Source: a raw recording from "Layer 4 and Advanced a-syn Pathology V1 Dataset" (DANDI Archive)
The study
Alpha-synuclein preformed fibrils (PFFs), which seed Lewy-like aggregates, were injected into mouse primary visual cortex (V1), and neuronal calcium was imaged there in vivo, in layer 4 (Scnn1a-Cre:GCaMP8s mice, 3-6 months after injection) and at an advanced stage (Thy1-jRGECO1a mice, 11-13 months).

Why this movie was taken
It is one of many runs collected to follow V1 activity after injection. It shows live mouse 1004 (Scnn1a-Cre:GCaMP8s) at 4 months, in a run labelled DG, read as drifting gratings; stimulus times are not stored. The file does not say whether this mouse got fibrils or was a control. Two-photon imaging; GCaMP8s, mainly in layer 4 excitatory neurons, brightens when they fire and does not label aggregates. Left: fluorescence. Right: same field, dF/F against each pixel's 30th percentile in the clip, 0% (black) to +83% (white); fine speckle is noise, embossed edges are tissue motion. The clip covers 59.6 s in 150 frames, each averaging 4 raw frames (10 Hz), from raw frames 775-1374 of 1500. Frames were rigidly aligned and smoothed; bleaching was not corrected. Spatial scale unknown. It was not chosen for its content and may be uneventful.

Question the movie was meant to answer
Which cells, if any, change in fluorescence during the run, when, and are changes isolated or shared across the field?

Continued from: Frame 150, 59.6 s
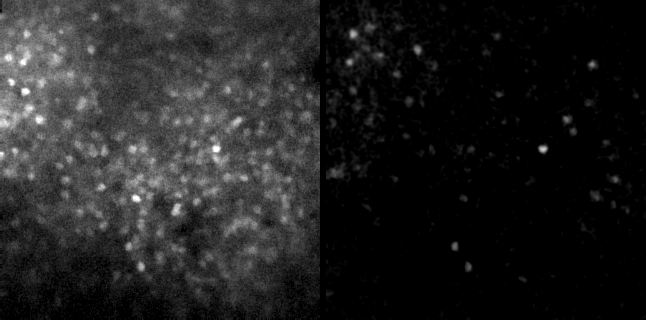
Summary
Layer 4 excitatory neurons normally receive thalamic input and amplify it recurrently while inhibition keeps firing sparse. Spikes admit calcium, which brightens GCaMP8s until the calcium is cleared. Here activity passes among small, changing groups of neurons while the whole field is repeatedly driven together. The clip opens in a shared rise that peaks at 0.8 s, the largest of the minute (about 22% above baseline). Brief rises follow, including 5.2, 8.4, 10.0, 12.4, 14.4 and 18.0 s, each with partly different strong responders; two cells that led near 1 s lead again at 8.4 s. A longer spell from about 21 to 25 s ends concentrated near the bright cluster. After a lull at 35.2-36.0 s, activity rebuilds to a widely spaced burst at 40.4 s that outlasts the haze. After near silence around 50.0 s come rises at 52.0, 53.2, 56.4 and 58.0 s. By 59.6 s nearly everything has dimmed except a few cells, led by a right-hand soma. Many onsets take 0.4 s or less. Somatic decays typically take one to several seconds, longer than the roughly 0.2 s half-decay reported for jGCaMP8s in fly neurons (PMC10060165), so firing probably dwindles rather than stopping at once.

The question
Largely answered. At least 126 somata show a clear rise (over 30% above their surroundings), 63 of them more than once, usually only a few strongly at a time. Isolated responses are clear: the survivors at 11.6 and 34.0 s, a soma at 36.4 s while the field is below baseline, and the right-hand soma still strongest at 59.6 s. Changes are also shared: about twenty abrupt field-wide rises of 10-22% occur, and more than twice as many somata stand out during high haze as during low. The haze is probably mostly neuropil calcium. Somata that never respond brighten only by about as much as the tissue around them, unlike a brightness change, and keep their contrast within about 10%, unlike a large focus shift; small focus shifts may add at 54.0 and 59.6 s. In other work, V1 neuropil signals are strong and coherent over at least 200 micrometres (PMC5519560). Similar fluctuations occur in a spontaneous run from this mouse a month later. Without stimulus times or treatment, the movie cannot assign responses to gratings or pathology.

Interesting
1. Shared rises recur irregularly, with onsets from under 1 s to over 6 s apart. The 2 s spacing seen at 8.4-12.4 and 56.4-58.0 s does not persist: across the clip, correlation at 1.6-2.0 s barely reaches what irregular fluctuations give. Arousal, visual drive or ongoing cortical state could pace them. Confidence in the irregularity is fair, in the cause low. Full-run spectra with pupil, locomotion, stimulus times and a calcium-insensitive reference fluorophore would separate these.

2. Somata mostly join the shared rises rather than lead them. Of 116 abrupt single-cell onsets, 68 fall in the same 0.4 s step as a field-wide jump or the next, and only 12 in the two steps before, fewer than chance. A few cells do start early, at 36.4, 51.6 and 55.6 s. Common input reaching dendrites and axons first, or simply faster calcium changes in thin processes, could explain the order. Aligning every rise at the raw 10 Hz rate against shuffled onsets would test it.

3. Several bright-cluster somata stay bright throughout with little dF/F. High expression, raised resting calcium or steady firing, which a within-clip baseline would hide, could explain this. The persistence is clear; the cause is a guess. Lifetime imaging of a suitable calcium sensor, targeted recording and post hoc staining for alpha-synuclein aggregates would distinguish them.

